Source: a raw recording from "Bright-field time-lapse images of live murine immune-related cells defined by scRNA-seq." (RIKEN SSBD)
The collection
Single live mouse cells were filmed in bright field (Nikon Ti2-E, 20x objective), then isolated by an automated cell picker and profiled by single-cell RNA sequencing, which gave each cell its type. One set covers three cell lines (T cell, leukemia, hematopoietic progenitor); the other, which includes this movie, covers primary peripheral blood mononuclear cells (CD4+ T, CD8+ T and B cells).

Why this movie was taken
It is one recording of many, pairing a cell's live appearance with its sequenced type; it was not chosen for any event and may be uneventful. It shows one primary CD4+ T cell. There is no fluorescent marker: grey levels are optical contrast and depend on focus. One focal plane; 30 frames, 1 min apart, 0 to 29 min. The field is a 32 x 32 µm crop, enlarged 4x (0.08 µm per pixel as shown; original 0.32 µm), with fixed contrast and no frames dropped or averaged. The crop appears to be re-centred on the cell in each frame (inferred), so travel across the dish cannot be read. Any other cell in view is of unknown type. No treatment or control is recorded; medium, temperature and substrate are unknown.

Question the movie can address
What do the outline, size and internal bright-field texture of this cell look like over 29 min, and do they change?

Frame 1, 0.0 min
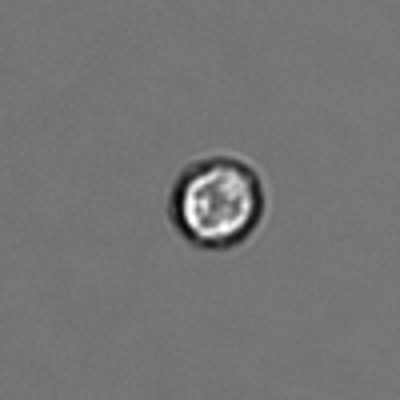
This CD4+ T cell is a helper lymphocyte, a small circulating cell that normally rests until its receptor meets peptide on MHC class II. In resting T cells generally, a compact nucleus fills most of the volume, leaving a thin shell of cytoplasm with few mitochondria. A cortex of actin, tied to the membrane by ERM proteins, keeps the cell round and supports short microvilli. When chemokine or antigen signals arrive, such cells loosen that cortex, polarise with a leading edge and a trailing uropod, and crawl or spread; prolonged activation enlarges them over many hours. The recording asks whether this cell, whose identity comes from later sequencing, holds or changes its form over 29 min.

At the start the cell is rounded and unpolarised, about 7.5 µm across, as expected for a small, probably resting lymphocyte. Its outline is nearly circular, with only a slight bulge on one flank, too faint to call a protrusion. It touches no neighbour, and its smooth, unbroken margin gives no sign of blebbing or lysis. The mottled interior probably reflects clumped chromatin and overlying organelles, but the bright and dark rims are largely refraction at the cell edge, so they cannot be read as nuclear envelope or cytoplasm.

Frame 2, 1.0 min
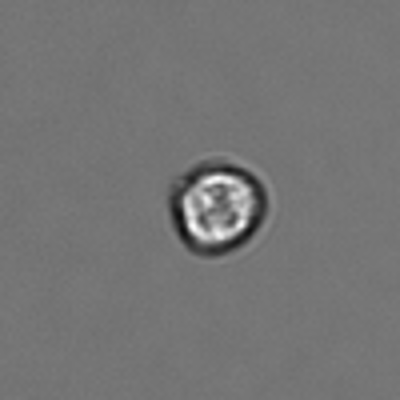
The T cell's surface is not static: within a minute its outline has gone from nearly circular to slightly angular, and a small, low-contrast fold with a notch now sits at the margin, with a faint shelf on the neighbouring edge. Local actin assembly pushing out a thin ruffle, or a brief local loosening of the cortex from the membrane, could do this in under a minute. A loosely attached cell could also have rolled, bringing the earlier faint bulge into a new position. One frame cannot separate these.

The interior mottling has also rearranged, which fits slight rotation or organelle and nuclear movement; a focus shift could contribute, so it is not evidence of chromatin change. The cell looks only marginally wider, too little to claim swelling or spreading. It has formed no clear leading edge or uropod, so the resting reading stands, though with a livelier cortex than the first frame suggested.

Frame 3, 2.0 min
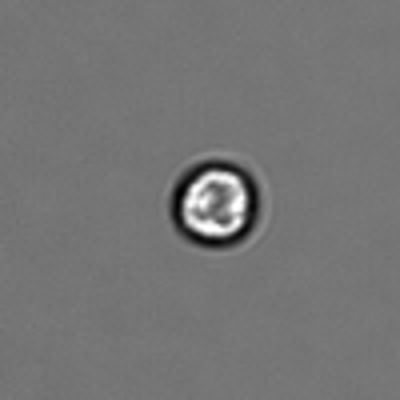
The T cell has taken back its surface fold within a minute and is compact and nearly round again, its greatest width down from almost 8 µm to about 7.5 µm. The notch and the shelf beside it are both gone, leaving a smooth margin. A transient ruffle or small bleb would end this way: actin in the protrusion disassembles or a new cortex forms under the membrane, and myosin II tension draws the surface in.

The cell has also begun to travel: the view follows it, but it has moved about 7.5 µm in this minute against the fixed shading of the imaging background. A round cell without a front is more likely to be carried by the medium than to crawl, although stage movement cannot be excluded. Rolling without slip over that distance would turn it by about a third of a revolution, so the fold could have turned out of view as well as retracted.

The edge and interior contrast are stronger, which fits a rounder, taller cell but also a focus shift, so neither a volume loss nor a chromatin change can be read from it. With no lasting protrusion or polarity, the cell shows no sign of active crawling or spreading.

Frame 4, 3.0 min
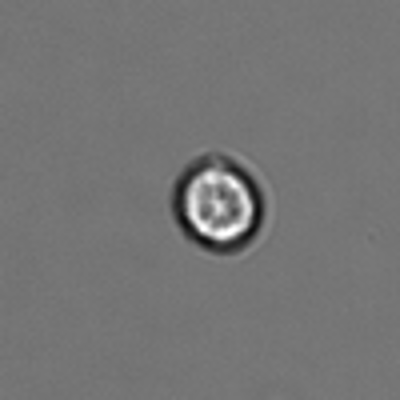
The T cell is pushing its surface out again: one pole has drawn into a blunt, low-contrast peak with a small gap in its rim, and the opposite pole has also extended slightly. The cell is now an oval of about 8.2 by 7.2 µm, where it was about 7.5 µm and nearly round a minute ago. The soft contrast at the peak suggests a thin layer of cytoplasm beyond the main cell body, as a small actin-driven ruffle or a shallow bleb would give. A second protrusion so soon after the first withdrew suggests repeated cycles of extension and retraction.

Extension at both ends is not the front-and-rear asymmetry of a crawling T cell, so this is not yet polarisation. Yet the cell moved about 10 µm against the fixed background in this minute, so it is probably being carried along loosely held, and tipping or rolling could also make it look oval. The interior mottling has regrouped around a bright centre, which fits such turning of the cell or nucleus, or a focus change.

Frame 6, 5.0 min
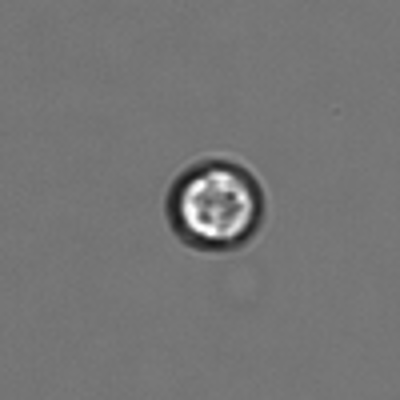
The T cell has withdrawn its peak and is nearly round again, about 7.9 by 7.4 µm. The peak was gone by 4 min, but the outline was then still angular, with a broad, soft bulge on another flank; by 5 min that had smoothed too, leaving only a faint thickening elsewhere on the rim. Protrusion thus appears brief and unfixed in place, as expected if weak spots in the cortex open and are sealed by new actin, with myosin II tension restoring roundness. One bulge carried around by a rolling cell would look similar, and the cell is still being carried, about 5.5 µm in each of these two minutes against the fixed background.

As the long axis shortened, the short axis widened slightly, so the cell probably redistributed its volume without swelling. The interior passed from a bar-like dark band to separate patches, too fast for real chromatin remodelling; turning or focus is likelier. The cell has kept no lasting front or rear, so it remains unpolarised, with a restless surface.

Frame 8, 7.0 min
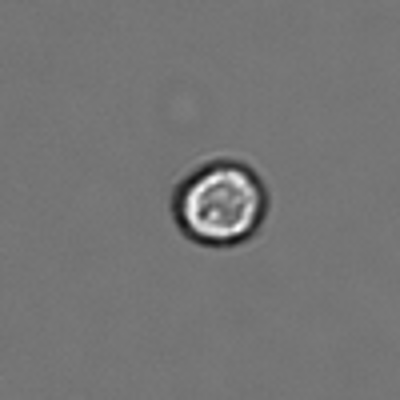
The T cell goes through another brief surface excursion and recovers, without building a lasting front. By 6 min its outline had become boxy, about 8.1 by 7.5 µm, with a broad, low-contrast bulge along the flank next to the faint rim thickening seen at 5 min. By 7 min that bulge is gone, and the cell is a compact, slightly angular oval of about 7.9 by 7.1 µm with one blunt shoulder elsewhere. The thickening may have been an early stage of the bulge, which actin pushed out or local cortical weakening let through before myosin II tension drew it back. Rolling could still contribute, since the cell moved about 10 µm and then 5 µm against the fixed background in these two minutes.

The smaller profile at 7 min is within the cell's earlier range, so it need not mean lost volume. The interior now looks more even, with a paired dark and bright spot near one edge. This may be a vesicle or other refractile organelle turned into focus, but bright field cannot identify it.

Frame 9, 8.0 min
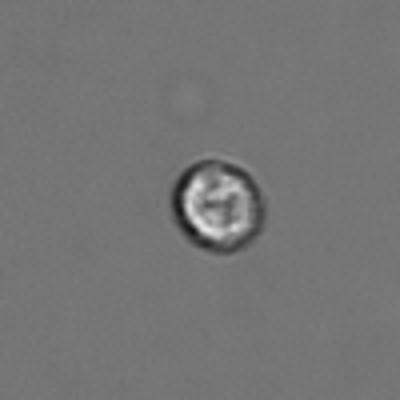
The T cell has almost stopped travelling and has begun another shallow surface excursion in a new place. After being carried roughly 40 µm since 1 min, it moved only about 1 µm against the fixed background in this minute, as if it had settled on or stuck to the dish, although the current or stage may simply have stopped.

One flank and the adjoining pole now bulge slightly behind a softer, lower-contrast margin, ending in a small blunt corner, while the opposite side keeps a smooth, crisp rim. The weak contrast fits a thin layer of cytoplasm, either pushed out by actin or let through where the cortex has loosened. Tilt of the cell could soften one side in the same way. The long axis has swung to a new direction, yet the profile, about 8 by 7.1 µm, is hardly changed in area, so the cell has redistributed its contents or turned without measurable swelling.

The paired spot seen at 7 min is gone, and a branched dark band crosses the centre. An organelle rotating out of the focal plane would explain this, though a focus shift remains possible. One soft flank is not yet a leading edge, and no uropod opposes it.

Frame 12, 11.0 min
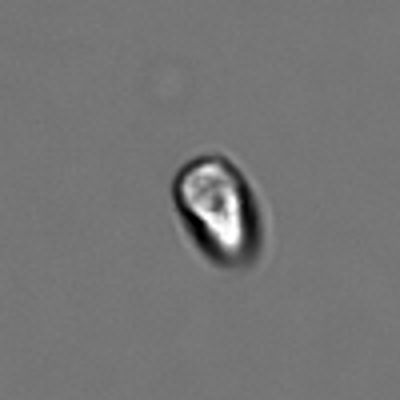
The T cell has abruptly broken its round symmetry and, for the first time, looks polarised. The soft flank seen at 8 min was still soft at 9 min and had firmed by 10 min, when the adjoining margin was the softer part of an otherwise nearly round cell. By 11 min the cell is a teardrop of about 9.5 by 6 µm, with a broad, mottled end that probably holds the nucleus and, on that softened side, a tapering end with little visible texture.

In migrating T cells generally, RhoA and myosin II contraction at the rear squeezes cytoplasm and nucleus forward, while ERM proteins help form a uropod. The taper could be such a uropod, since these often protrude out of the plane of migration [PMC2928276] and its tip is blurred. However, the cell stays close to where it came to rest, moving at most about 2 µm in any minute against the fixed background, so it is not crawling steadily and front and rear remain guesses. The taper points roughly the way the cell was carried earlier, so a cell held at one place and drawn out by residual flow is another possibility. A tilted cell would also look tapered, and the extreme contrast there is partly refraction, so tilt probably contributes.

The narrowing alongside lengthening argues for redistributed volume over swelling. My picture of a merely restless, unpolarised cell is now weaker, though one frame cannot show that this shape will last.

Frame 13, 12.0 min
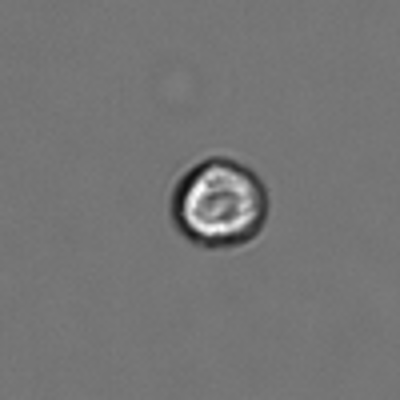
The T cell has lost its teardrop shape within a minute and rounded up to about 7.9 by 7.3 µm, so the polarity suggested at 11 min was not sustained. Against the fixed background, its broad end stayed where it was while the tapering end was taken back by about 2 µm, leaving one blunt corner and a slightly uneven margin on the opposite side. The cell therefore rounded up in place instead of stepping forward. The projected area is only about 7% smaller than that of the teardrop, which supports redistribution of much the same volume, not swelling.

If the taper was real, cortical tension from myosin II probably pulled it in before a stable front and rear formed. Migrating T cells normally keep a stable uropod [PMC2808253], so my uropod reading is now weaker. A loosely attached cell that tilted and then settled back would look much the same, and the less extreme edge contrast fits that too.

The mottling is again central, within an oval, dark-edged zone. This could be the nucleus returning to the middle, but turning or focus could also produce it.

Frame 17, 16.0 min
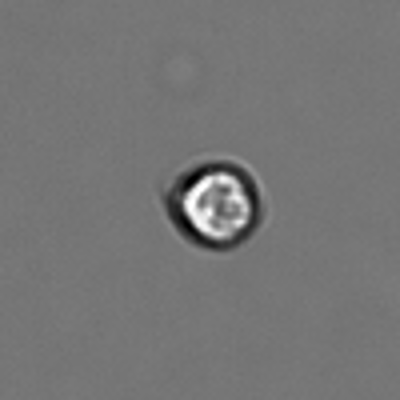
The T cell held a compact, nearly round body for about three minutes, then drew one flank into a small pointed corner by 16 min. Its cortex stayed active meanwhile: the margin was softer and thicker on this flank at 13 min, softer on the opposite flank at 14 min, and gently angular all round at 15 min.

The new point is narrow, with a faint wisp beyond the main rim, and the cell measures about 8 by 7.4 µm including it. Local actin assembly could have pushed it out, or the membrane could be stuck to the dish there and stretched as cortical tension pulls the body round. A narrow tip on a round body is harder to explain by tilt alone than the earlier teardrop was.

The body has not narrowed behind the point, so the cell is not clearly repolarising. The interior mottling changed every minute, which still fits turning or focus shifts better than chromatin remodelling.

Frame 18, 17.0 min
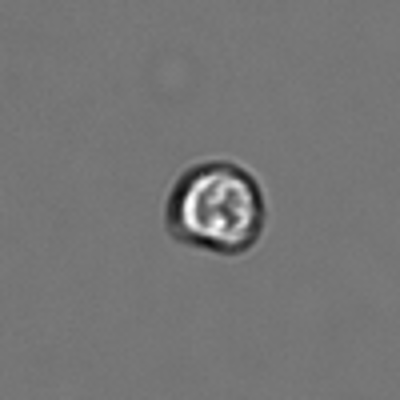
The T cell has replaced its narrow point with a broad, blunt lobe slightly farther round the margin, and the side next to the lobe has flattened and dipped slightly inward. The lobe is soft and low in contrast, as a thin pocket of cytoplasm would be. Actin may have widened the protrusion as its tip withdrew, while myosin II tension held the neighbouring cortex in. A bleb filling beside a stiffer patch of cortex could also look like this.

The wisp beyond the point is gone, so if the membrane was stuck to the dish there, it has let go. Rolling could have shifted the point, but it does not easily account for the new inward dip.

The cell is about 7.8 by 7.5 µm, within its earlier range, so swelling is not indicated. The interior is now a curved dark band around a bright spot near the flattened side, again probably turning or focus. One lobe without a tapered opposite end is still not polarity.

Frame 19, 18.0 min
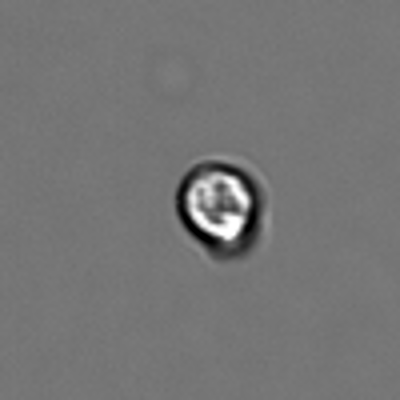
The T cell has shifted its protrusion to the other end of the flattened side: the earlier lobe has withdrawn, and the shoulder across the dip has become a soft, blunt lobe with a small notch at its base. Cytoplasm probably flowed out where the cortex was weak, or new actin pushed the membrane there, while myosin II tension drew the old lobe in. The interior bright spot has swung part of the way round in the same sense, so the cell may have turned by some 40°. That alone fits poorly, because the lobe has moved about twice as far and the flattened side stays nearly in place.

The body narrows slightly toward the lobe, giving a profile of about 8.2 by 6.8 µm without a larger area, so volume was probably redistributed without swelling. This is mild asymmetry, weaker than the 11 min teardrop and not established polarity. The stronger edge contrast and the bright wedge pointing at the lobe may come from a taller body or a focus change, so the wedge cannot be called an organelle.

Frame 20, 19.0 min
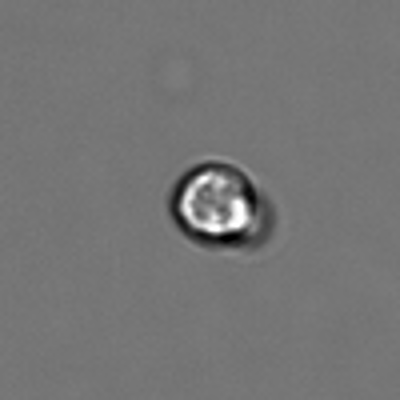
The T cell now carries its clearest thin protrusion so far, a broad, pale cap wrapped around roughly a quarter of the margin. The bright wedge, the flatter side and the lobe of 18 min have all shifted round the cell by about the same angle, some 50°, so the lobe was probably carried round by a turn of the whole cell while it widened into the cap. Since 16 min the protrusion has moved one way round the margin, so it may be one site that has persisted and partly ridden on this turning, instead of several that opened and closed.

The cap has almost no internal texture, so it is probably thin cytoplasm without the nucleus or many organelles. Part of the body's own rim persists beneath it. A bleb lifted off its old cortex could look like this, but so could an actin-rich lamellipodium seen beside a thicker body.

The main body stays nearly round, about 7 µm across, and the cap brings the length to nearly 9 µm, so swelling is not indicated. A one-sided protrusion lasting several frames is suggestive of a front, but no uropod opposes it and the cell hardly moved against the fixed background, so it is not crawling.

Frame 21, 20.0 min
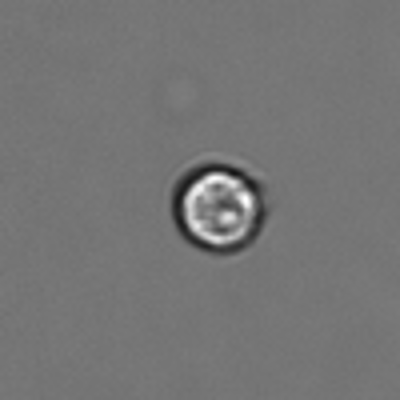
The T cell has pulled its pale cap back into the body within a minute, so the one-sided protrusion I called suggestive of a front did not last. Its outline is again nearly circular, about 7.5 by 7.3 µm. The main body is slightly wider than the roughly 7 µm seen beneath the cap, as expected if the cap's cytoplasm flowed back in, though a focus change could also alter the apparent width.

A bleb would end this way: actin and myosin II rebuild a cortex under the lifted membrane and contract it. A collapsing lamellipodium, or a cap turned beneath the body, remains possible. The flank near one end of the former cap keeps two tiny corners with a thin, paler rim between them, perhaps where retraction or cortical repair is incomplete.

The bright wedge is gone and a rounded bright spot lies nearer the centre, which probably reflects the rounder body's optics or turning. No front or rear remains.

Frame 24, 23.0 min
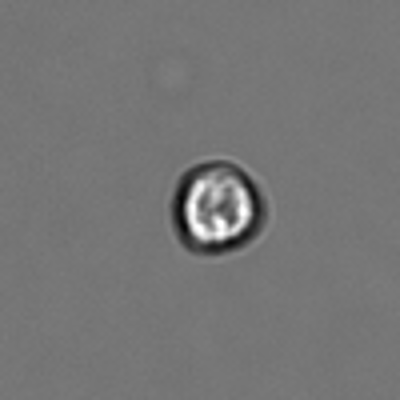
The T cell went through two more surface excursions on nearly opposite flanks and rounded up after both. At 21 min a thin, almost textureless cap lifted along the flank that had kept two tiny corners and a paler rim. This supports my reading that repair there was incomplete, since a weak cortex could let cytoplasm flow out again, although renewed actin assembly would look similar.

By 22 min the cap was gone, and the far side carried a narrow spout, with a bright gap in the rim between two dark points. This could be a small membrane fold or bleb neck, or membrane stuck to the dish as the body pulled away. The interior mottling kept the same orientation from 21 to 22 min, so a turn in the plane of the dish is unlikely to have carried the cap round, and the spout is probably a second site.

The spout has now been taken back, leaving a compact, bluntly angular cell of about 7.6 µm. Over this last minute the whole mottled pattern turned by about 25 to 30°, so the body or its nucleus does rotate as the surface changes. Its size shows no sustained swelling, and the switching sides argue against stable polarity.

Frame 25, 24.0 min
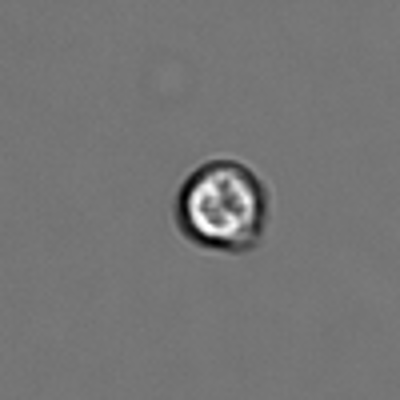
The T cell has pushed out another small protrusion, a blunt corner where the rim fades and the bright inner zone opens into pale, nearly textureless cytoplasm. On both sides the margin runs almost straight into the corner, so the body is slightly drawn toward it, about 8 by 7.2 µm overall. Local actin assembly, or cytoplasm pressed by myosin II tension through a weak patch of cortex, would give such a thin pocket. Membrane stuck to the dish is also possible.

The cell probably turned as well: the bright interior wedge and the soft shoulder seen at 23 min seem to have shifted the same way round. Turning alone does not explain the corner, because the rim near the wedge was intact a minute ago, though a tilt could have brought a hidden fold into view.

The slightly narrower body fits redistributed volume, not swelling. The opposite side stays smoothly rounded with no uropod, so this is one more local excursion without established polarity.

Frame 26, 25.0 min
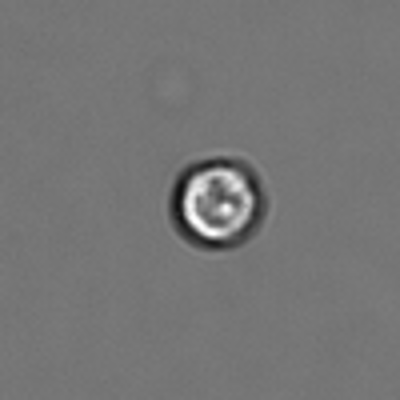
The T cell has taken back its corner within a minute and is nearly round again, about 7.9 by 7.5 µm. The bright inner zone, open at the corner at 24 min, is now a closed ring, so the pale cytoplasm there has probably flowed back as actin and myosin II rebuilt and tightened the cortex. If membrane was stuck to the dish at that point, it has come free.

Recovery may be incomplete: the rim on that side and along the adjoining flank is broader and softer than on the opposite side, with a slight blunt shoulder. The corner's cytoplasm may have spread into a thin layer around that flank, or a small tilt may have softened it. The slightly wider profile is within the cell's earlier range and could partly reflect focus, so it does not show swelling.

The interior now has a compact bright spot near the centre, toward the former corner, where a bright wedge lay before. Turning or focus explains this more easily than organelle transport. No front or uropod remains.

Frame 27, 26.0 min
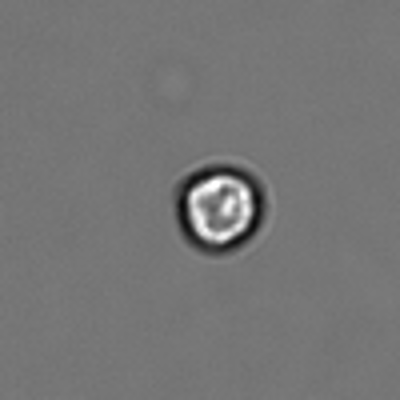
The T cell has finished taking back the surface left soft after its last excursion. The broad, low-contrast flank of 25 min is now as crisp as the rest of the margin, and the cell is compact, about 7.4 by 7.3 µm. Any thin cytoplasm there has probably flowed back as actin and myosin II tightened the cortex, although a small tilt settling back would also sharpen that side. This supports my reading that recovery at 25 min was incomplete.

The smaller profile and even, dark rim fit a rounder, taller cell or a focus change, and need not mean lost volume. The body is still slightly angular, with a faint blunt shoulder on the side opposite the recovered flank, too slight to call a new protrusion.

The compact interior spot is now a short bar and the bright inner zone is more angular, which turning or focus could produce. The cell remains unpolarised.

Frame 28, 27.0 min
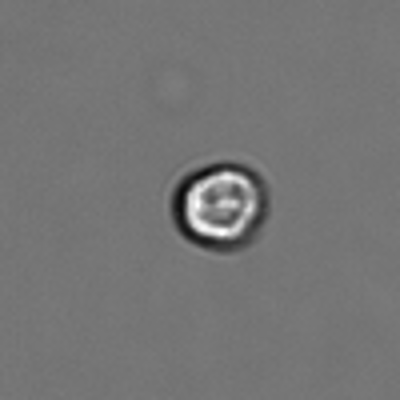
The T cell is letting its surface out again along one flank, apparently near the one it had just drawn in at 26 min. The rim there is now broader and paler, fading at a blunt corner, while the opposite side stays dark and crisp and has lost its faint shoulder. A cortex not yet fully rebuilt could give way again under myosin II tension, much as I suggested for 20 to 21 min, or new actin could be pushing the membrane out. A slight tilt would also soften one side and darken the other, and this shallow change does not rule it out.

The cell is now an oval of about 7.8 by 7.2 µm, inside its earlier range, so swelling is not indicated. The bright interior bar has swung to a new angle while the flattened stretches of the body's margin seem to have stayed put. The nucleus or organelles may therefore have shifted within the cell, though tilt or focus could mimic this. No uropod opposes the soft flank.

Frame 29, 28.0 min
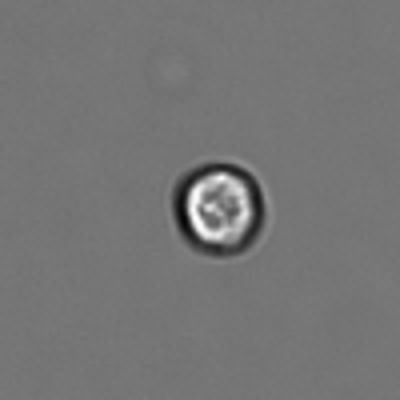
The T cell has drawn in the flank it was letting out at 27 min, so that excursion too lasted no more than about a minute or two. The rim there is dark and crisp again and the fading blunt corner is gone, as expected if actin and myosin II restored the cortex under the membrane. A tilt settling back would also even out the rim, and for so shallow a change it remains a serious alternative.

Next to the former corner, the adjoining pole now reaches out slightly. The bright inner zone dims there into a small, nearly textureless patch, perhaps a little cytoplasm moved along the margin, but the rim stays closed and this is not a clear protrusion. The cell is about 7.5 by 7.3 µm, so swelling is not indicated.

The interior bar has become an oblique, broken bright streak away from the recovered flank, probably through turning or focus. The cell remains unpolarised.

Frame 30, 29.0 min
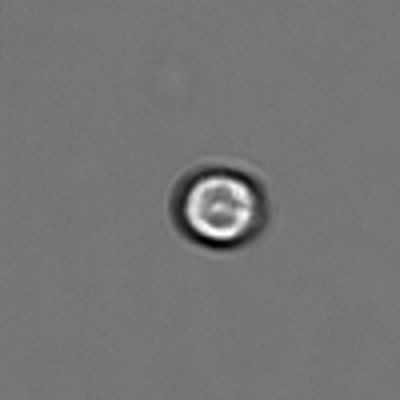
The T cell ends the recording still remodelling its surface: it has drawn in the pole that reached out at 28 min and let out a pale, blunt bulge on the adjacent flank, with a milder softening of the rim on the opposite side. It is now an oval of about 8 by 6.8 µm. The shorter axis shrank as the other lengthened, which favours redistributed volume over swelling. The bulge lies outside a rounder, almost intact bright zone, so it is probably thin cytoplasm, let through a weak cortex or pushed out by actin. Tilt alone would not readily soften both sides, but turning could have carried the dim patch of 28 min to this flank.

The interior is now a bright spot between darker areas, again most easily explained by turning or focus.

Over 29 min the cell stayed small, with brief, shifting excursions, no lasting front or uropod, and no visible lysis. It was carried some 40 µm in the first seven minutes and then stayed within a few micrometres of one place, so its later surface activity did not drive sustained crawling. It is viable-looking and restless, but its shape alone cannot show whether it was resting or receiving signals.

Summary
This CD4+ T cell is a small helper lymphocyte whose shape generally reflects a contest between its contractile actin–myosin II cortex and local actin assembly or cortical weakening. It was rounded at 0 min, then repeatedly let out shallow pockets of probable thin cytoplasm and took most back within a minute or two, a pace that fits bleb retraction in other cells (1–2 min, PMC4632591). Between 1 and 7 min it was also carried roughly 40 µm against the fixed imaging background, at 5 to 10 µm per minute, without a front; this was probably passive, though stage movement cannot be excluded. From 8 min it stayed within a few micrometres, as if settled or held. It raised folds and bulges at 1, 3 and 6 min. At 11 min it briefly became a teardrop of about 9.5 by 6 µm, but rounded up in place by 12 min. A point (16 min), lobes (17 and 18 min) and a broad pale cap (19 min) followed, withdrawn by 20 min. Further excursions included those at 21, 22, 24, 27 and 29 min. Weak cortical sites sealed by new actin and myosin tension would explain this, but rolling, tilt and focus probably contributed. The cell kept no front or uropod.

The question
The movie answers this partly. Outline is the clearest part: it alternates between nearly round (0, 12, 20 and 26 min) and asymmetric (11, 17, 19, 24 and 29 min), without sustained polarity. Size shows no sustained trend: the cell mostly measures 7 to 8 µm across, and its projected area stays within about 8% of its mean. Smaller profiles tend to come with stronger contrast, so rounding, height or focus probably explains part of the variation; profiles alone cannot establish volume. The interior stays mottled while its pattern rearranges. From 22 to 25 min the pattern turns as a unit by about 20 to 30° per minute, so turning of the body or nucleus explains at least some of the change; elsewhere tilt and focus cannot be separated from organelle movement. Resting versus stimulated state is not answered.

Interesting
The cell may keep or reopen one weak cortical site. From 16 to 19 min the protrusion moved one way round the margin, by roughly 160°, while the interior appeared to turn the same way, and a cap rose at 21 min beside the incompletely smoothed flank of 20 min. The spout of 22 min does not fit, since the interior had not turned in the plane since 21 min, so other sites also open. Confidence is low to moderate. Imaging F-actin, myosin II and membrane every few seconds would separate blebs, where membrane precedes actin, from ruffles and show whether sites persist.

The teardrop rounded up with its broad end in place and about 7% less projected area (11 to 12 min). This could be a failed polarisation attempt, a held cell drawn out by flow, or a tilt; confidence is low. Three-dimensional imaging with a uropod marker, with and without chemokine, would test it.

The cell's arrest at 7 to 8 min, before its largest deformations, could mean that contact with the dish triggered them. Confidence is low, because smaller excursions came earlier and the current or stage may simply have stopped. Uncropped footage with neighbouring cells, on adhesive and non-adhesive surfaces, would show.

